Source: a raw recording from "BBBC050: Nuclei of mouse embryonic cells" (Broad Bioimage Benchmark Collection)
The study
The collection holds 3D fluorescence time-lapses of 15 live early mouse embryos, set to run from the fertilized egg towards the blastocyst, published as a benchmark for nucleus segmentation. Eleven embryos carry H2B-mRFP1 (IX71 microscope) and four H2B-mCherry (CV1000); "train" and "test" name these two sets, not treatments.

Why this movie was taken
It is one of the four H2B-mCherry recordings and was not chosen for any event. It shows one embryo with no recorded treatment or stimulus. Grey is histone H2B-mCherry, which marks chromatin, including that of any polar bodies; cell outlines are not labelled. 20x oil lens; each frame is a maximum projection of 51 planes 2.0 µm apart, so nuclei at different depths can overlap. Field 93 x 89 µm, 0.2 µm per pixel (0.8 µm raw, enlarged 4x). There are 11 frames, 8 h 20 min apart, from 0 to 83 h 20 min after imaging began (times inferred from file names and the 10 min acquisition interval). Only every 50th time point is archived, so whole divisions and movements can fall between frames and single nuclei cannot be tracked reliably. Time since fertilization is unknown. Light smoothing, one fixed contrast with gamma 0.55 (brightest spots clip), no registration or bleaching correction.

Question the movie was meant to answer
How do the number, size, brightness and arrangement of the labelled chromatin bodies compare from frame to frame?

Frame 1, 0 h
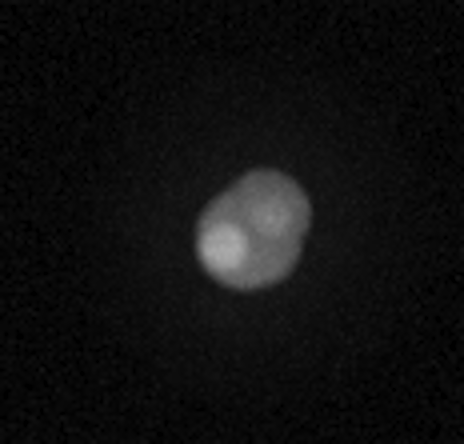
A mouse embryo spends its first days dividing without growing, partitioning the egg's cytoplasm into ever smaller cells. At fertilization, the egg completes meiosis, discarding a second polar body, and maternal and paternal chromatin form separate pronuclei. These replicate their DNA, move together and break down, and their chromosomes first share a spindle region at the first mitosis. In other mouse embryos, cleavage then leads through compaction to a blastocyst with an outer trophectoderm and an inner cell mass. H2B-mCherry incorporates into nucleosomes, so this recording follows how chromatin is divided among nuclei; cell borders and cytoplasm stay unseen.

The embryo is most likely still a zygote in interphase. Two large, smooth, dim nuclei, each roughly 16–18 µm across, lie against or over one another near its centre, as expected of apposed pronuclei whose decondensed chromatin fills a large volume. No condensed chromosomes are visible, so neither nucleus is in mitosis. Two round brighter bodies, about 9–10 µm and 7 µm wide, lie within the pronuclear outlines and are probably nucleolar precursor bodies holding labelled histone. The other three embryos of this set also show such bodies inside their pronuclei, and mouse pronuclei typically carry one large precursor body each, together about 600 µm³ (PMC6101414), close to the volume of these two. Overexpressed H2B can enter nucleoli in cultured cells (PMC6165600). Polar-body chromatin lying over a pronucleus, or simple overlap for the fainter body, cannot be excluded. Two overlapping two-cell nuclei remain possible; later counts should help decide.

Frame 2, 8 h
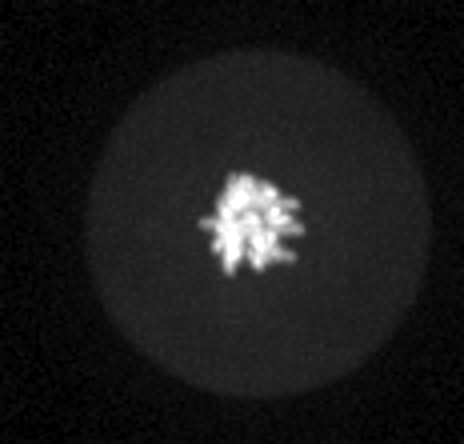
The embryo has entered its first mitosis. Both pronuclei are gone, and a single cluster of condensed chromosomes about 20 µm across sits near the centre of one undivided cell, which settles the earlier question: this is a zygote, not a two-cell embryo. Rod-like arms project from the cluster, so this is probably prometaphase or a metaphase plate seen face-on; no separated sets indicate anaphase. Condensation packs labelled nucleosomes tightly, explaining the brightness.

The cytoplasm now glows faintly and evenly, outlining a cell nearly 70 µm wide. Most likely, unincorporated H2B-mCherry that import had held in the pronuclei spread through the cell once their envelopes broke down. In other mouse zygotes, maternal and paternal chromosomes initially assemble separate spindles that then align; this projection cannot separate the genomes.

The two bright round bodies inside the pronuclei have gone with them. This suits nucleolar precursor bodies, which disperse into the cytoplasm when the nuclear envelope breaks down in maturing oocytes (PMC6101414), and any histone they held could have added to the glow. The chromosomes could hide one of them, so the identification stays probable. No polar-body chromatin is detectable beside the cell.

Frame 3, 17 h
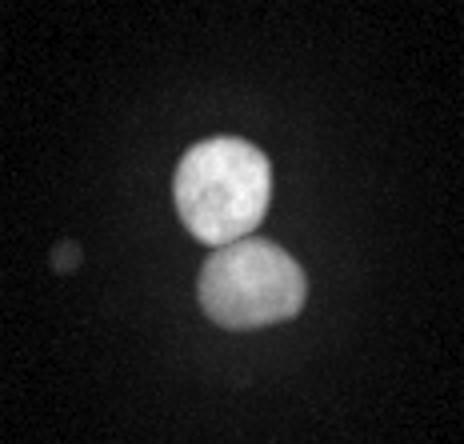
The embryo has completed its first chromosome segregation and is most likely at the two-cell stage. The mitotic cluster has given way to two similar nuclei, each nearly 20 µm across, whose smooth outlines and even label show decondensed chromatin inside re-formed envelopes. Anaphase and cytokinesis fell between frames, and with no cell borders visible, a binucleate cell cannot be strictly excluded. Near contact in projection need not mean the nuclei touch.

The cytoplasmic glow has largely faded, consistent with the new nuclei re-importing free H2B-mCherry. The nuclei are now roughly two to four times brighter than the pronuclei were at 0 h, although similar in size, so the embryo has probably gone on making and importing labelled histone. One nucleus is brighter, with a dim patch that may be a nucleolar precursor body excluding chromatin; its blurrier sister is probably deeper, though unequal histone content is possible. In other mouse embryos, the long two-cell interphase brings the main activation of the embryonic genome, which this marker cannot report.

A dim body about 7 µm wide lies just beyond the zygote's earlier edge, clear of both nuclei, so it is probably polar-body chromatin. It was not detectable at 0 or 8 h, perhaps because it lay too deep or had not yet gained enough label.

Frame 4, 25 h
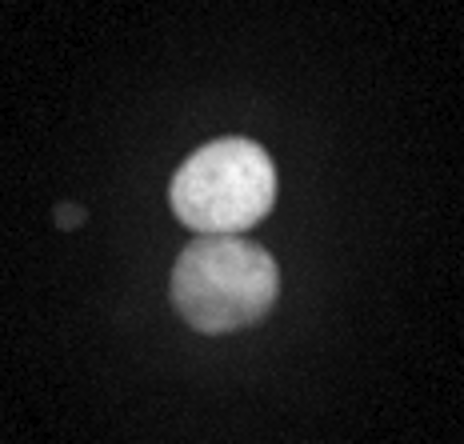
The embryo is still in its two-cell interphase. The same number of nuclei remain, each about 20 µm across with smooth outlines and diffuse label, so neither has visibly condensed its chromosomes. In other mouse embryos, this cycle lasts most of a day because a short S phase is followed by an unusually long G2. These nuclei have therefore probably replicated their DNA, but projected brightness cannot confirm it.

Chromatin in the brighter nucleus now looks more finely mottled. Small dim spots replace the broader patch seen at 17 h, perhaps because nucleolar precursor bodies and surrounding chromatin are reorganizing, though a turned nucleus could look similar. Its sister remains dimmer and blurrier, still consistent with greater depth.

The nuclear pair and the small outlying body have turned the same way by roughly 15°, suggesting the whole embryo rotated. That body, still dim, single and about 7 µm wide, is increasingly convincing as polar-body chromatin attached to the embryo.

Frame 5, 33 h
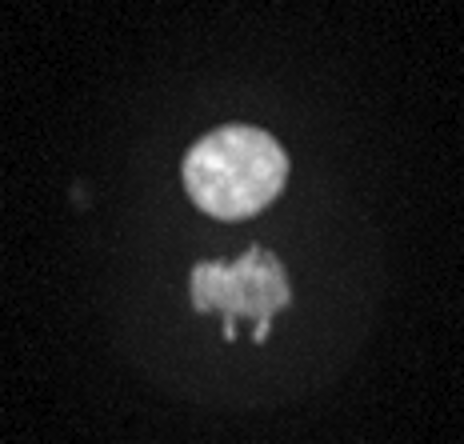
One blastomere has entered the second mitosis while its sister remains in interphase. In the deeper cell the smooth nucleus has given way to an irregular chromosome mass about 20 µm across, with two rod-like arms projecting outward. This is probably prometaphase, since no compact plate or separated sets are visible. Faint cytoplasmic label now traces a rounded region roughly 55 µm wide around these chromosomes, consistent with envelope breakdown releasing unincorporated histone, as in the zygote.

This asynchrony makes the binucleate alternative from 17 h unlikely, because nuclei sharing cytoplasm, and so active CDK1, usually enter mitosis together. Sister blastomeres in other mouse embryos also often divide at slightly different times.

The interphase nucleus keeps a smooth outline but now contains several bright clumps. These are probably pericentromeric heterochromatin gathering into chromocentres in late G2, though very early prophase is possible.

The presumed polar-body chromatin has become smaller and fainter, perhaps through degradation, bleaching or a change in depth.

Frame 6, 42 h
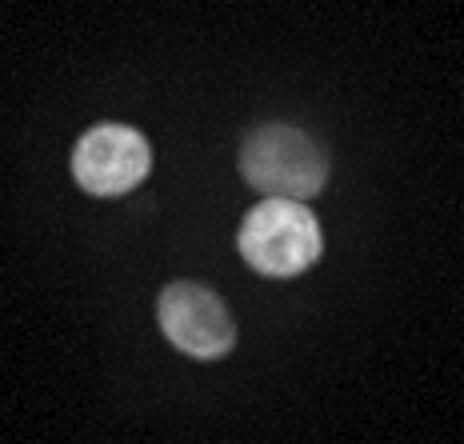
Both blastomeres have completed the second cleavage, and the embryo is now most likely at the four-cell stage. The asynchrony seen at 33 h has resolved within one interval: the condensed chromosomes and the interphase nucleus have been replaced by four smooth-edged nuclei with decondensed chromatin, all in interphase. The faint mitotic cytoplasmic glow has also faded, consistent with re-formed nuclei importing free histone.

The new nuclei are about 16 µm across, versus roughly 20 µm before, so each holds about half the volume. Cleavage without growth gives each nucleus less cytoplasm, and therefore less imported material, to build from.

Two nuclei are sharp and bright, while two are dimmer and blurrier, probably deeper. This depth difference would suit a tetrahedral arrangement, common in four-cell mouse embryos, though sister pairs cannot be assigned. Dim patches edged by brighter chromatin in the sharp nuclei are probably nucleoli or their precursors.

The presumed polar body is barely detectable: only a very faint patch remains, and its identity is uncertain.

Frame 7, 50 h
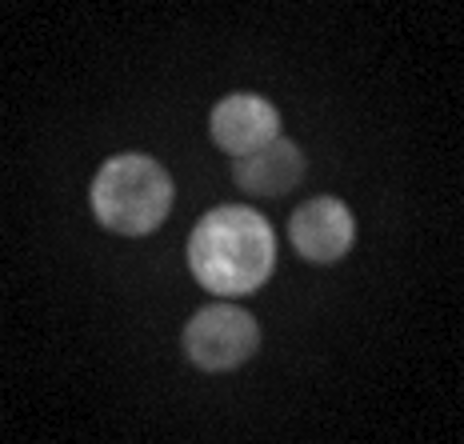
The embryo is partway through its third cleavage and is most likely at the six-cell stage: two of the four blastomeres have divided, while the other two remain in interphase. Six nuclei are now visible in two size classes, two about 17–18 µm across and four about 13–15 µm. The smaller ones hold roughly half the volume of the larger, as expected for newly formed daughters beside undivided cells. The divisions themselves fell between frames, and a hidden nucleus could raise the count.

The undivided nuclei appear slightly larger than the 16 µm at 42 h, probably because they kept importing protein and replicated their DNA. The brighter one has coarse clumps beside a dim patch, probably chromocentres and a nucleolus, perhaps in late G2.

The two that divided may descend from the blastomere that led at 33 h, but lineage cannot be traced. Most nuclei look dimmer than the sharp pair at 42 h, perhaps through histone dilution, bleaching or depth. The presumed polar body is no longer detectable.

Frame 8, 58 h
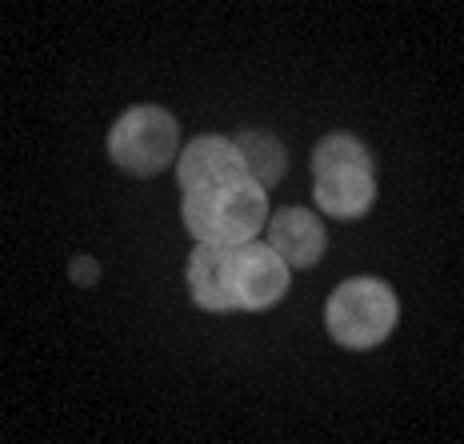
The embryo has moved past the eight-cell stage and probably begun its fourth cleavage. At least ten nuclei are now visible, against six at 50 h, although overlaps in the central cluster make the count uncertain. All are smooth-edged and in interphase, so the intervening mitoses fell between frames. About four nuclei are near 12 µm across and most others 13–15 µm. This suits a mixed population in which the smaller nuclei are newer daughters, so blastomere cycles probably remain out of step; lineage cannot be traced. The brightest chromatin clumps seen at 50 h are gone, and dim patches with brighter rims probably mark nucleoli.

In other mouse embryos, E-cadherin-dependent compaction begins around the eight-cell stage, and later divisions place some cells inside. Nuclear crowding cannot establish either here, since overlap in projection is not depth.

A dim, round body about 6.5 µm wide lies outside the nuclei. If it is the earlier presumed polar body, its disappearance reflected depth or being hidden, rather than degradation or bleaching.

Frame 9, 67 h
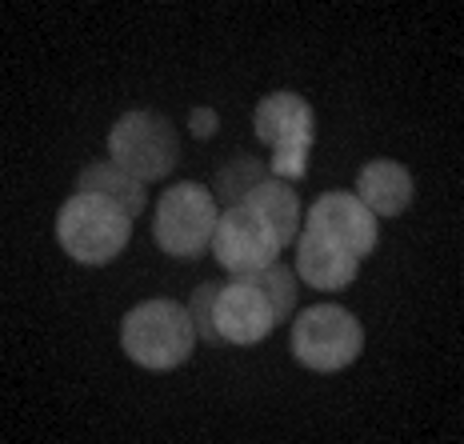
The embryo has nearly completed its fourth cleavage and is now around the 16-cell stage. About 17 chromatin masses are visible, against at least ten at 58 h. All but one are smooth interphase nuclei, mostly 11–14 µm across, and overlaps make the count uncertain. The exception is a bright bar about 12 µm long and half as wide, partly over another nucleus: probably a metaphase plate seen edge-on, with sister chromatids not yet separated. Blastomere cycles therefore remain asynchronous, but whether this cell is finishing the fourth cleavage or starting the fifth is unclear. No obvious cytoplasmic glow surrounds it, perhaps because little free histone remains.

Nuclei are dimmer overall, probably through histone dilution or bleaching. They span a wider area, roughly 70 µm, but no clear nucleus-free cavity exists. In other mouse embryos, inner and outer cells now begin diverging; this projection cannot assign them. The small body, probably the polar body, lies a quarter-turn around the embryo, through embryo rotation or its own drift.

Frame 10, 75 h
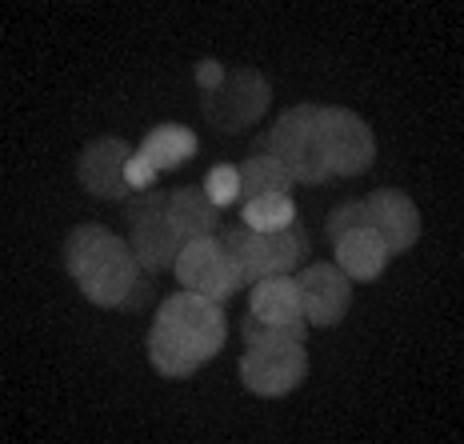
The embryo is partway through its fifth cleavage, between the 16- and 32-cell stages. About 25 chromatin masses are visible, against about 17 at 67 h, though overlaps make this a rough count. Most are smooth interphase nuclei about 10–15 µm across; the larger ones have probably not yet divided.

Four compact, bright bodies, about 6–11 µm long, form two neighbouring pairs, probably late-telophase sisters whose chromatin has not yet decondensed. Unequal sizes within each pair may reflect tilted, flattened discs, but pyknotic or fragmenting nuclei from dying cells remain possible. Since mitosis usually takes about an hour or less, these are not simply the lingering products of the metaphase seen at 67 h.

Interphase nuclei have dimmed again, consistent with histone dilution or bleaching. No clear nucleus-free cavity is visible, though projection could hide a small one. In other mouse embryos, cavitation begins around the 32-cell stage. The probable polar body now lies at the periphery.

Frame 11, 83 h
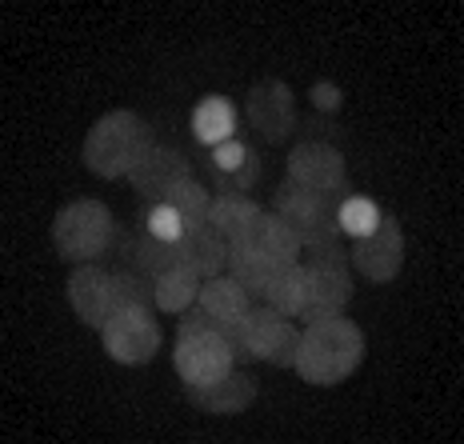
The embryo is approaching the 32-cell stage, but some of its cells are probably dying or arrested. About 25 smooth interphase nuclei, mostly 10–14 µm across, now form a crowded, overlapping group, against roughly 21 at 75 h. Decondensation of the four compact bodies seen at 75 h could account for that rise, as could further divisions, but overlap makes the difference uncertain.

Four compact bright bodies are again present, now rounder and about 5–9 µm across; two lie side by side and two far apart. Telophase sisters should have decondensed well within eight hours, so these may be a new set; alternatively, the earlier bodies were already dying cells that persisted. Fresh telophase sisters fit poorly: the touching bodies differ at least twofold in labelled histone, and the separate pair lies nearly 40 µm apart, too far for daughters still so condensed. Pyknotic nuclei or chromatin fragments are therefore more likely. They could represent fewer than four cells, and neither the cause of their condensation nor apoptosis itself can be shown by histone label alone.

The probable polar body has shifted around the periphery, perhaps through embryo rotation. No clear nucleus-free cavity is visible, so this movie ends without evidence of a blastocyst.

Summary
The mouse embryo cleaves without growing overall, so each mitosis shares the egg's cytoplasm and replicated chromatin among smaller cells. Two probable pronuclei, holding two brighter bodies that are probably nucleolar precursor bodies (0 h), gave way to one condensed chromosome cluster (8 h), with faint cytoplasmic label consistent with free histone released at envelope breakdown. Two nuclei, brighter than the pronuclei, had formed by 17 h and stayed in interphase at 25 h. At 33 h one blastomere was in mitosis while its sister was not; four nuclei were present by 42 h.

Later cycles also ran out of step: six nuclei in two size classes at 50 h, at least ten at 58 h, and about 17 chromatin masses at 67 h, including a probable metaphase plate. Most divisions fell between frames. By 75–83 h the embryo was approaching the 32-cell stage, with about 25 interphase nuclei at the end. Four compact bright bodies at 75 h could be two telophase pairs or dying cells; four at 83 h are more likely pyknotic chromatin, suggesting some cell death. No cavity was evident. Compaction and inner or outer fate could not be read from histone label.

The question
The movie answers it partly. Number and size are clear through 50 h: single mitotic cluster (8 h), two nuclei of nearly 20 µm (17–25 h), four of about 16 µm (42 h), then six of mixed size (50 h). From 58 h overlap makes counts approximate; most nuclei measure 10–14 µm at 83 h. Interphase nuclei brighten two- to fourfold from 0 to 17 h, probably through continued supply and import of labelled histone. The sharpest nuclei then dim progressively from 33–42 h onward; dilution, bleaching and depth cannot be separated. Condensed chromatin is brighter than interphase chromatin at 67 h and in the compact bodies of 75–83 h, and brighter at 8 h than the pronuclei before it, but the chromosomes at 33 h are dimmer than the sister nucleus, so brightness alone does not report condensation. Arrangement changes from a central pair to a dispersed, then crowded group about 70 µm wide, without resolved depth. The small peripheral body seen from 17 h is only probably a polar body.

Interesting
1. Compact bright bodies appear at 75 and 83 h. Those at 75 h form two pairs with similar histone content, as sisters should; those at 83 h are unequal or far apart. They could be dying cells, fragments of one cell, or arrested mitoses. Death is moderately likely at 83 h, but continuity of the same bodies is unproven. The omitted 10-minute frames would show their origin; a caspase reporter or TUNEL would test apoptosis, and unlabelled or unimaged controls would test phototoxicity.

2. Estimated from projected diameters, total nuclear volume stays similar from two to four cells, then rises roughly two- to threefold by 67–83 h. If total cell volume is constant, nuclei occupy a growing share of each cell. Confidence is low to moderate; 3D segmentation with a membrane marker would measure this.

3. One blastomere leads at 33 h, and two of four have divided by 50 h. Its lineage might inherit a faster cycle. Asynchrony is well supported, inheritance is speculation. Tracking lineages in the full series, across several embryos, would test it, and could relate early division to inner or outer position.

